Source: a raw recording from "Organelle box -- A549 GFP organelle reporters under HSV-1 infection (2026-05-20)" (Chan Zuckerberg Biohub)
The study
Live A549 human lung adenocarcinoma cells, each well carrying one GFP-tagged organelle marker, were left uninfected or given mCherry-tagged herpes simplex virus 1 (HSV-1) at MOI 3 and imaged on a spinning-disk confocal. The collection covers eight markers, so that organelles can be followed with and without virus.

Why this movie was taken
It is one of 16 fields of infected well C3 with the COG8 marker; 9 fields of well D3 are the uninfected control. Nobody chose it for what it shows. Four panels of one field: top left, COG8-GFP (Golgi apparatus), maximum projection that may not span the whole cell depth; top right, label-free phase, one plane; bottom left, viral mCherry, which fills infected cells, one plane; bottom right, Hoechst (DNA), one plane. Eight frames, at 0, 3, 6, 9, 12, 15, 18 and 21 h after virus addition; 0.349 µm per pixel. Cells can move, divide or detach unseen between frames. Fluorescence has fixed contrast and gamma 0.7, and bright parts can saturate. Bleaching, drift and focus are uncorrected. Fields of one well may overlap and are not independent replicates.

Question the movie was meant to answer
Do the COG8-GFP signal, cell shape, nuclei and viral mCherry change over 21 h after virus addition, and if so when and in which cells?

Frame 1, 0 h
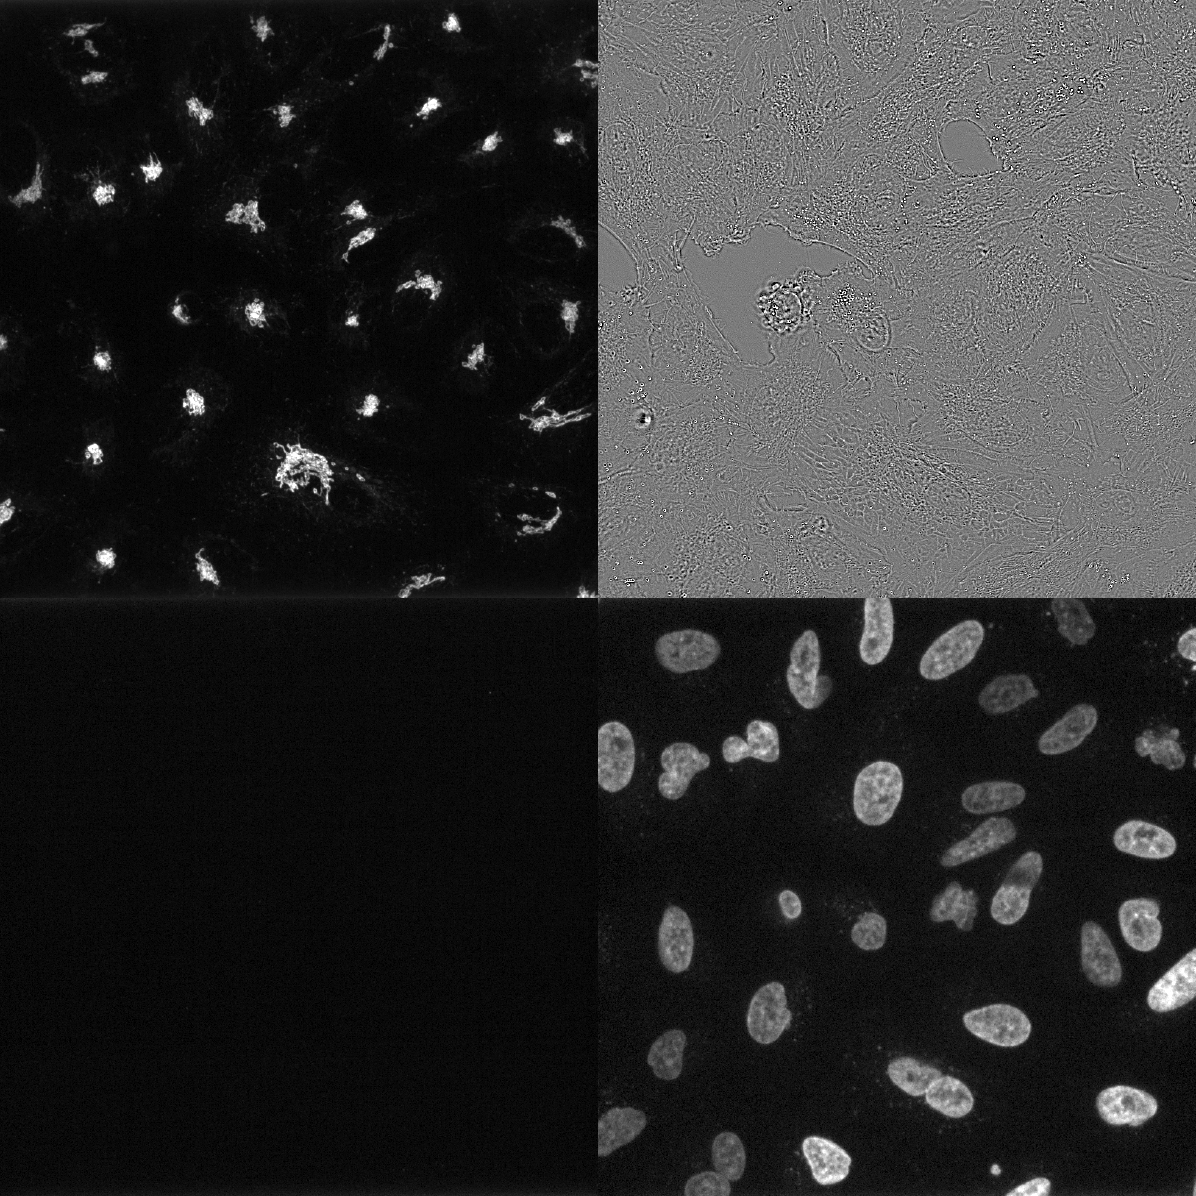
These are spread A549 lung epithelial cells whose Golgi is marked by GFP on COG8, a subunit of the COG complex. COG tethers vesicles that return enzymes to their proper Golgi cisternae, keeping glycosylation and secretion in order; microtubule motors normally gather the stacks into a ribbon beside the nucleus. HSV-1 is known from other work to send capsids along microtubules to the nucleus, copy its DNA there and finish enveloping virions on trans-Golgi and endosomal membranes, often dispersing the Golgi late in infection. The movie asks whether and when that happens here, with mCherry reporting viral gene expression.

At 0 h no cell shows mCherry, as expected before the virus has made protein. Most cells hold a compact COG8-positive Golgi next to the nucleus, while some stretch it into a ribbon along the nuclear edge. One large cell, probably binucleate, has a sprawling Golgi beside two touching nuclei. The sheet is nearly confluent and flat, with a few gaps. Several nuclei are already lobed, and a rounded, granular cell in the largest gap has a small nucleus and is probably unhealthy, so neither feature alone can later be blamed on virus.

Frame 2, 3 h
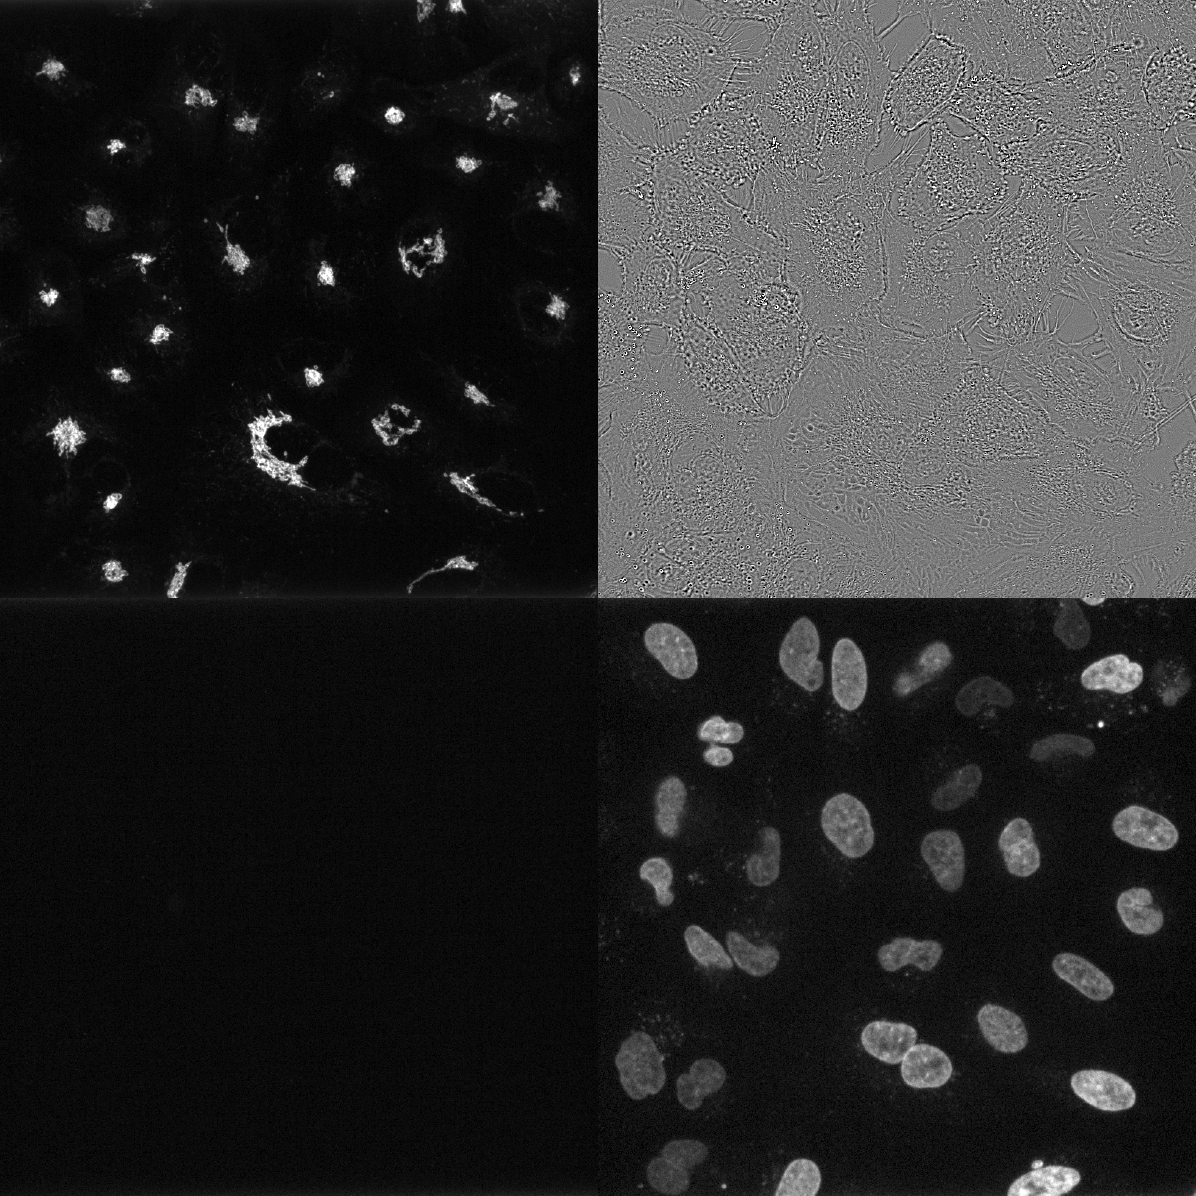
Three hours after virus addition almost no cell makes detectable mCherry, but one may have begun. A faint glow about 6 µm across, absent at 0 h, sits on a small rounded cell where the granular cell of the largest gap lay. It is only slightly above the strongest autofluorescence in uninfected fields, so it is a probable first sign of viral gene expression. Elsewhere incoming genomes could already be in nuclei, with too little reporter made and matured to see.

Most cells keep a compact COG8-positive Golgi, so there is no general dispersal. It is being remodelled in a few. The large, probably binucleate cell has drawn its sprawling Golgi into a dense crescent along its paired nuclei. In what appears to be the same cell just above and to its side, a compact Golgi has opened into a broken ring around the nucleus, and another cell higher in the sheet shows a similar ring. Normal microtubule-driven repositioning could do this; an early viral effect is only a guess.

Cells have spread into the largest gap and the small round hole, while others have drawn apart, leaving thin fibres across small new gaps. This could be ordinary motility or the first contraction. Nuclei have shifted and vary in Hoechst brightness, which a single plane cannot separate from height differences.

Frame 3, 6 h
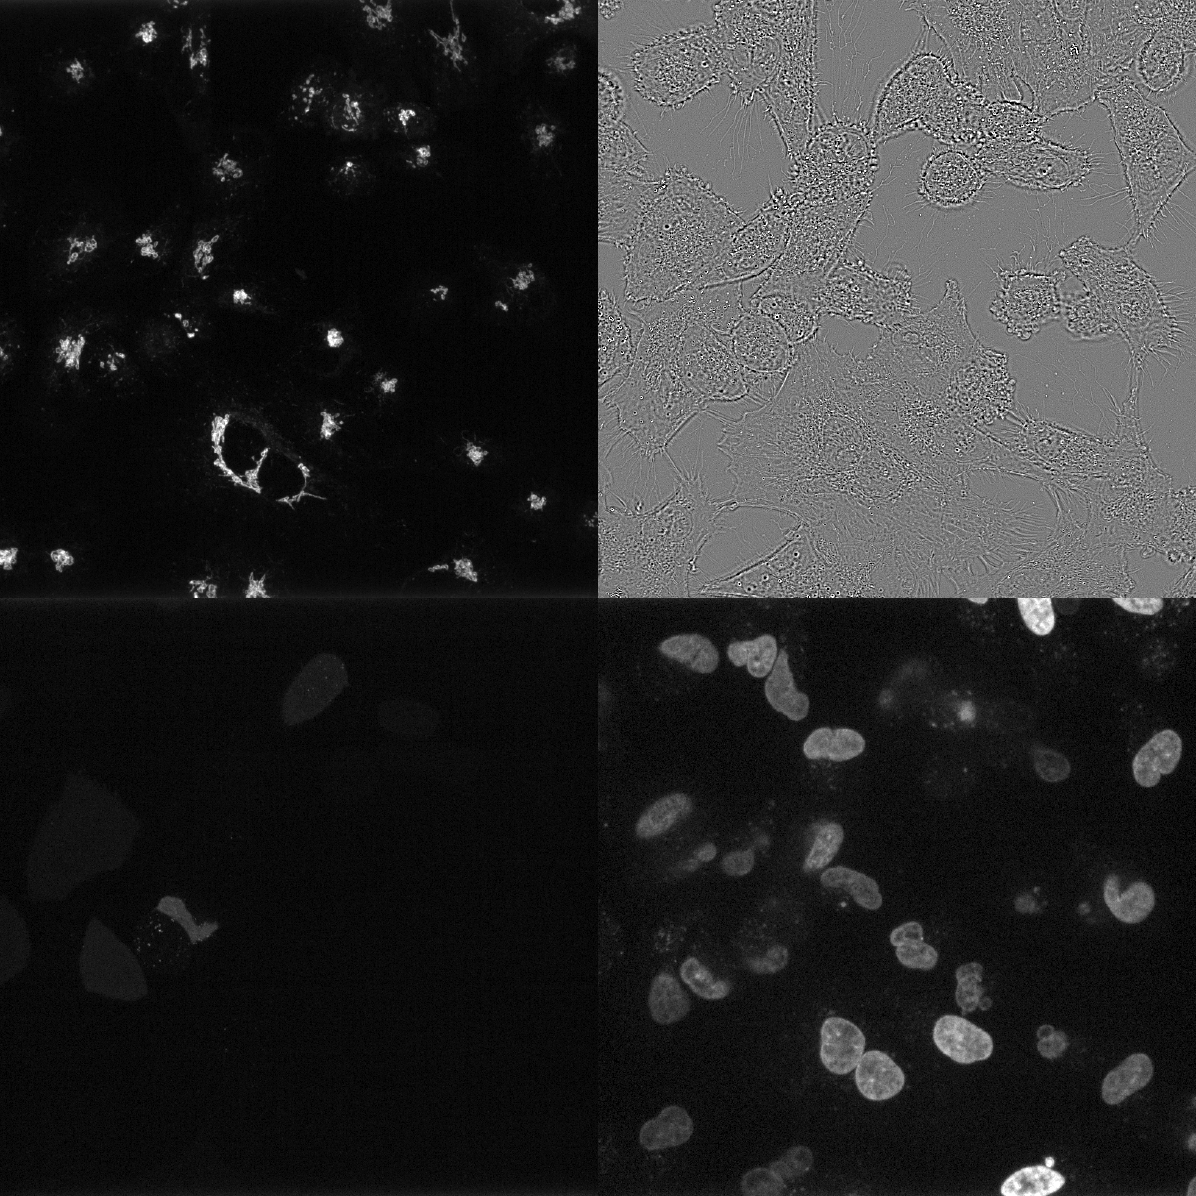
By 6 h HSV-1 gene expression is unmistakable but uneven. About six cells make viral mCherry, most faintly; one small, irregular cell, lying where the faint glow was at 3 h, is brightest. Timing of entry, dose or reporter maturation could explain the spread.

COG8-positive Golgi is broken into scattered pieces in the contracted mCherry-positive cell near the top and in another low on the left, but the large, faintly positive cell there keeps a looser central cluster. Most mCherry-negative cells keep compact clusters. The large binucleate cell, negative and flat, has stretched its Golgi into thin loops around both nuclei, showing that Golgi remodelling does not require detectable mCherry.

The biggest change is that the sheet has come apart. Many cells have contracted and thickened, opening wide gaps crossed by retraction fibres. Weakened adhesion and cytoskeletal contraction probably drive this, as in early HSV-1 cytopathic effect. Negative cells contract too; since two uninfected fields stay flat and nearly confluent at this time, they are more likely infected below detection, or reacting to virus, than stressed by imaging alone. Several nuclei now look small, lobed or blurred, probably partly because thickening cells lift them out of the plane.

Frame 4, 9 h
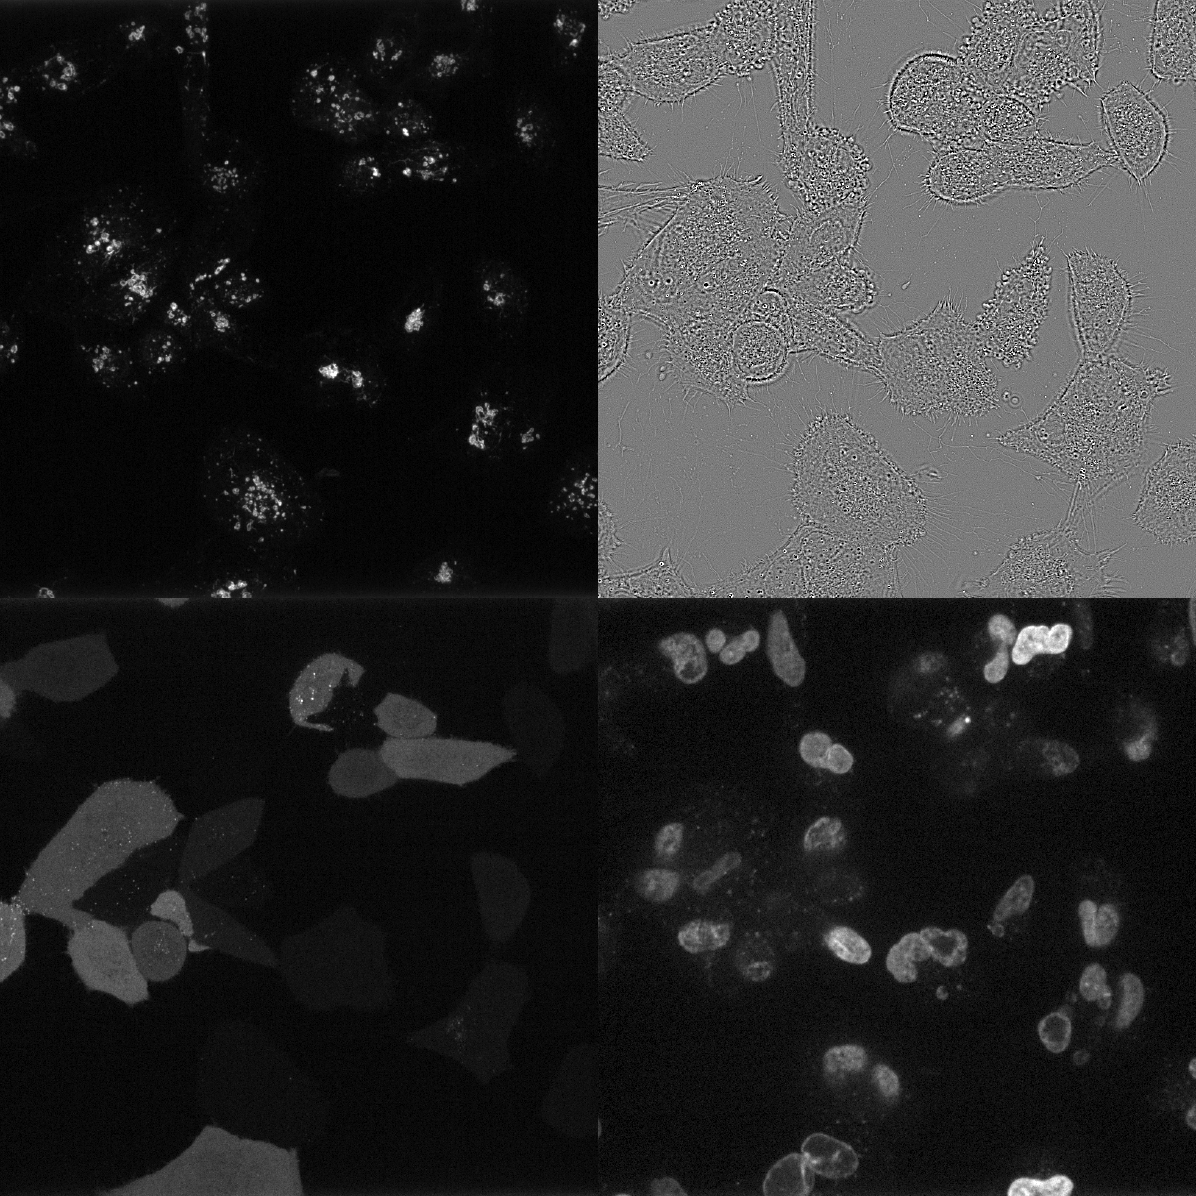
HSV-1 gene expression has now become widespread. Most cells make viral mCherry, and cells first positive at 6 h are much brighter. At MOI 3, this probably reflects uneven progress of the first infection round rather than cell-to-cell spread.

COG8-positive Golgi membranes have broken into dots in many cells. The large binucleate cell, now faintly positive, has shrunk, and its perinuclear loops have become scattered puncta around smaller nuclei. This suggests loss of microtubule-based ribbon organization or altered membrane traffic. An mCherry-negative granular cell keeps a compact Golgi, but a negative cell higher up has a loosened one, so the link is imperfect.

Several nuclei now show Hoechst at the rim around a darker interior, including both in the bright cell at the bottom. Such chromatin displacement is known where HSV-1 replication compartments expand, though viral DNA is not specifically labelled here. Cells continue to retract into islands; many contracted, negative cells at 6 h were probably infected below detection.

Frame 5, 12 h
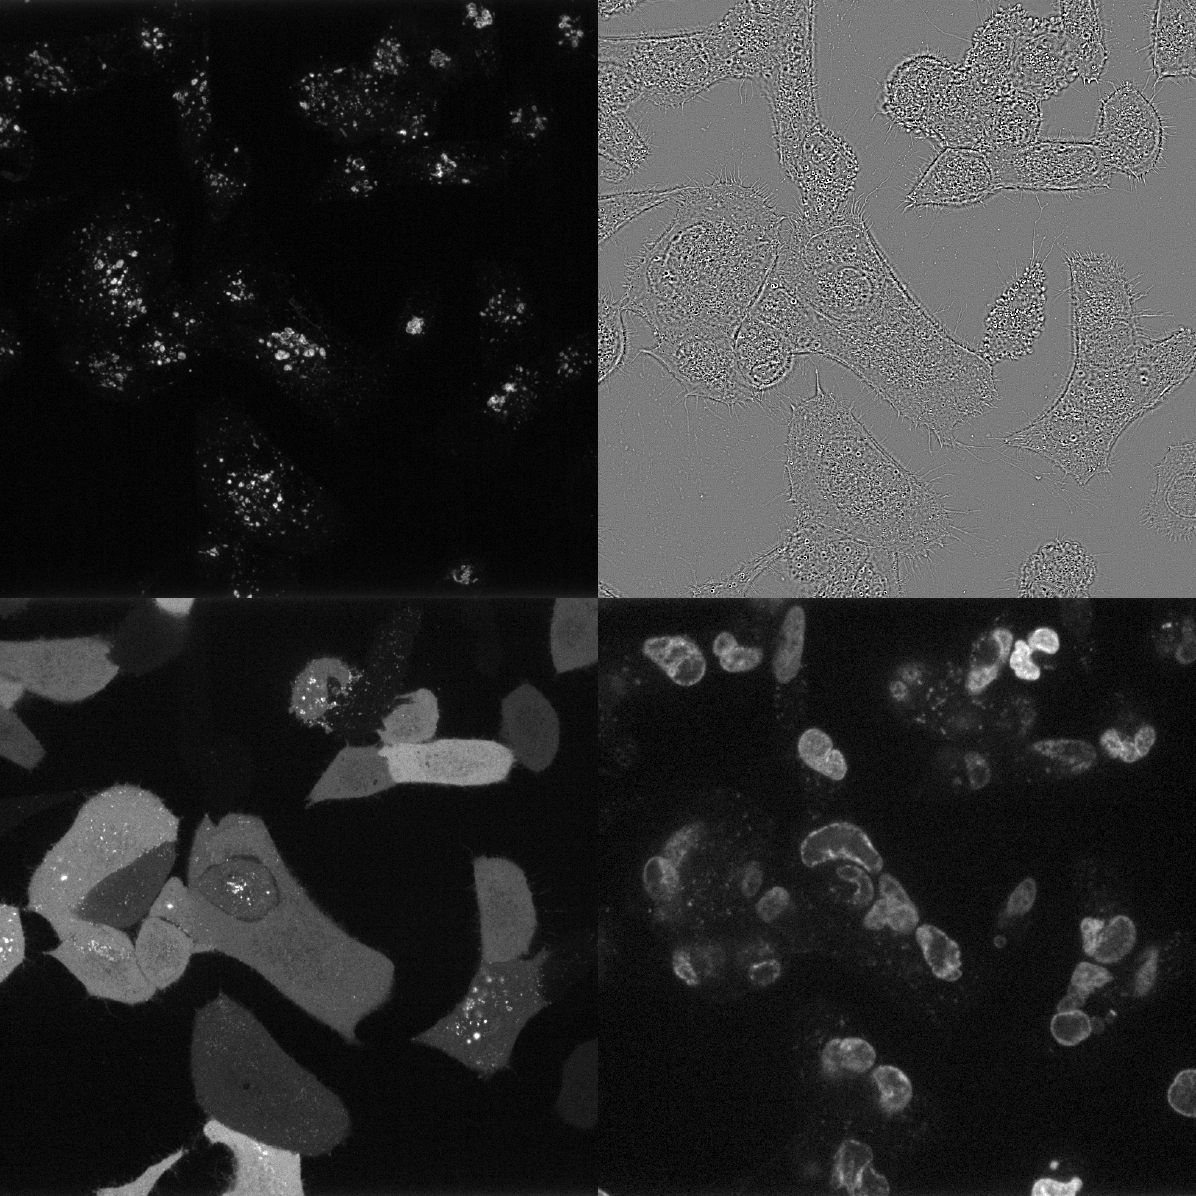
Infected cells now appear to be fusing. At 9 h three dim cells of unequal mCherry lay side by side near the centre; now one broad cell covers their area, with nearly even mCherry and several nuclei gathered near one another. Mixed cytoplasm explains this better than one cell spreading over the others, though the merger itself fell between frames. Viral gB, gD and gH/gL on infected cell surfaces are known to drive such fusion. A rounded cell with bright mCherry puncta, about a fifth dimmer than the syncytium, stays separate, enclosed by or stacked on it. A large syncytial nucleus is bent into a crescent against this cell, with its Hoechst at the rim; in entosis, too, the outer cell's nucleus becomes crescent-shaped (PMC10907354).

The syncytium keeps a sizeable COG8-positive cluster near its nuclei, while Golgi fragmentation advances elsewhere, including in the large binucleate cell, whose mCherry has risen. The shrunken granular cell remains negative with a compact Golgi. The tall cell above now carries a trace of mCherry and has scattered dots, so its Golgi change accompanies infection.

More nuclei show rim-weighted Hoechst, consistent with expanding replication compartments. Large mCherry puncta in several cells are probably lysosomal, since mCherry survives acid and proteolysis.

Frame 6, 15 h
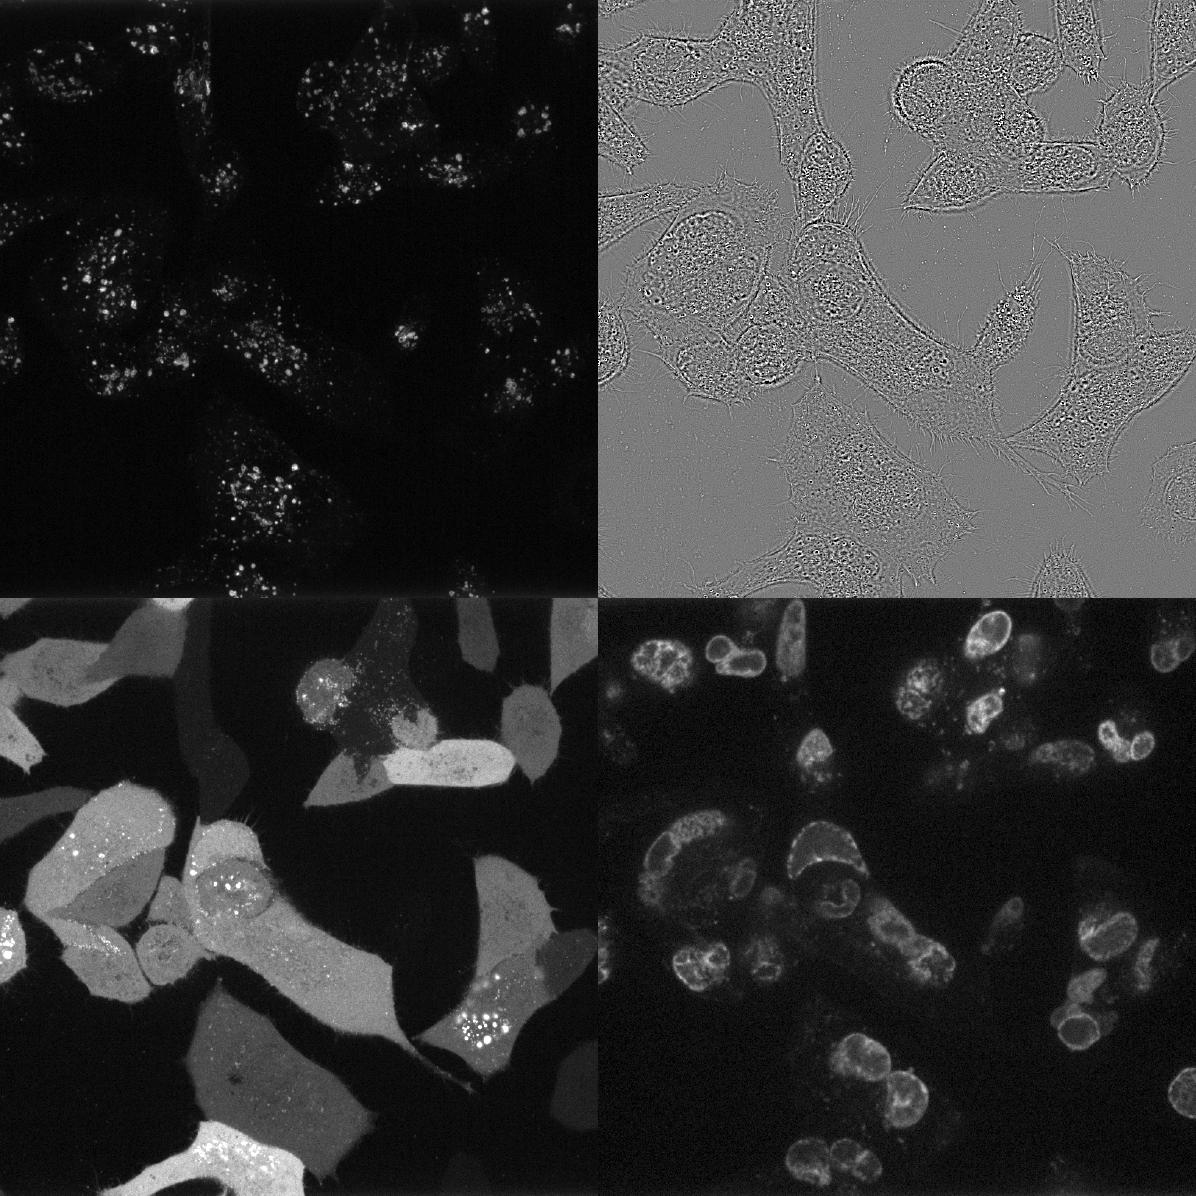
Infection is moving deeper into its late phase, and most remaining Golgi clusters are giving way. The syncytium's large COG8-positive cluster has broken into dots spread among its nuclei, so fusion only preceded Golgi dispersal there. Loss of microtubule organization, which HSV-1 ICP0 can cause (PMC2882321), or diversion of membrane into virion envelopment could do this. The syncytium's mCherry has risen, and it now trails a thin tail. The round cell still keeps its boundary and puncta. The crescent nucleus pressed against it now shows a clear interior inside a thin, beaded Hoechst rim.

The tall cell's mCherry has risen from a trace to a clear faint signal, so its earlier Golgi scattering probably reflected infection near or below detection. In the large binucleate cell, mCherry is higher and one nucleus has a clear Hoechst rim around a dense central body, while the other is patchier and partly out of focus. Elsewhere host chromatin is breaking into coarse patches and specks, including in one of the syncytium's nuclei. The granular cell shows at most a trace of mCherry, with a small Golgi only slightly looser.

Large mCherry bodies have grown or merged in the round cell and one cell to its right, fitting continued lysosomal or autophagic accumulation.

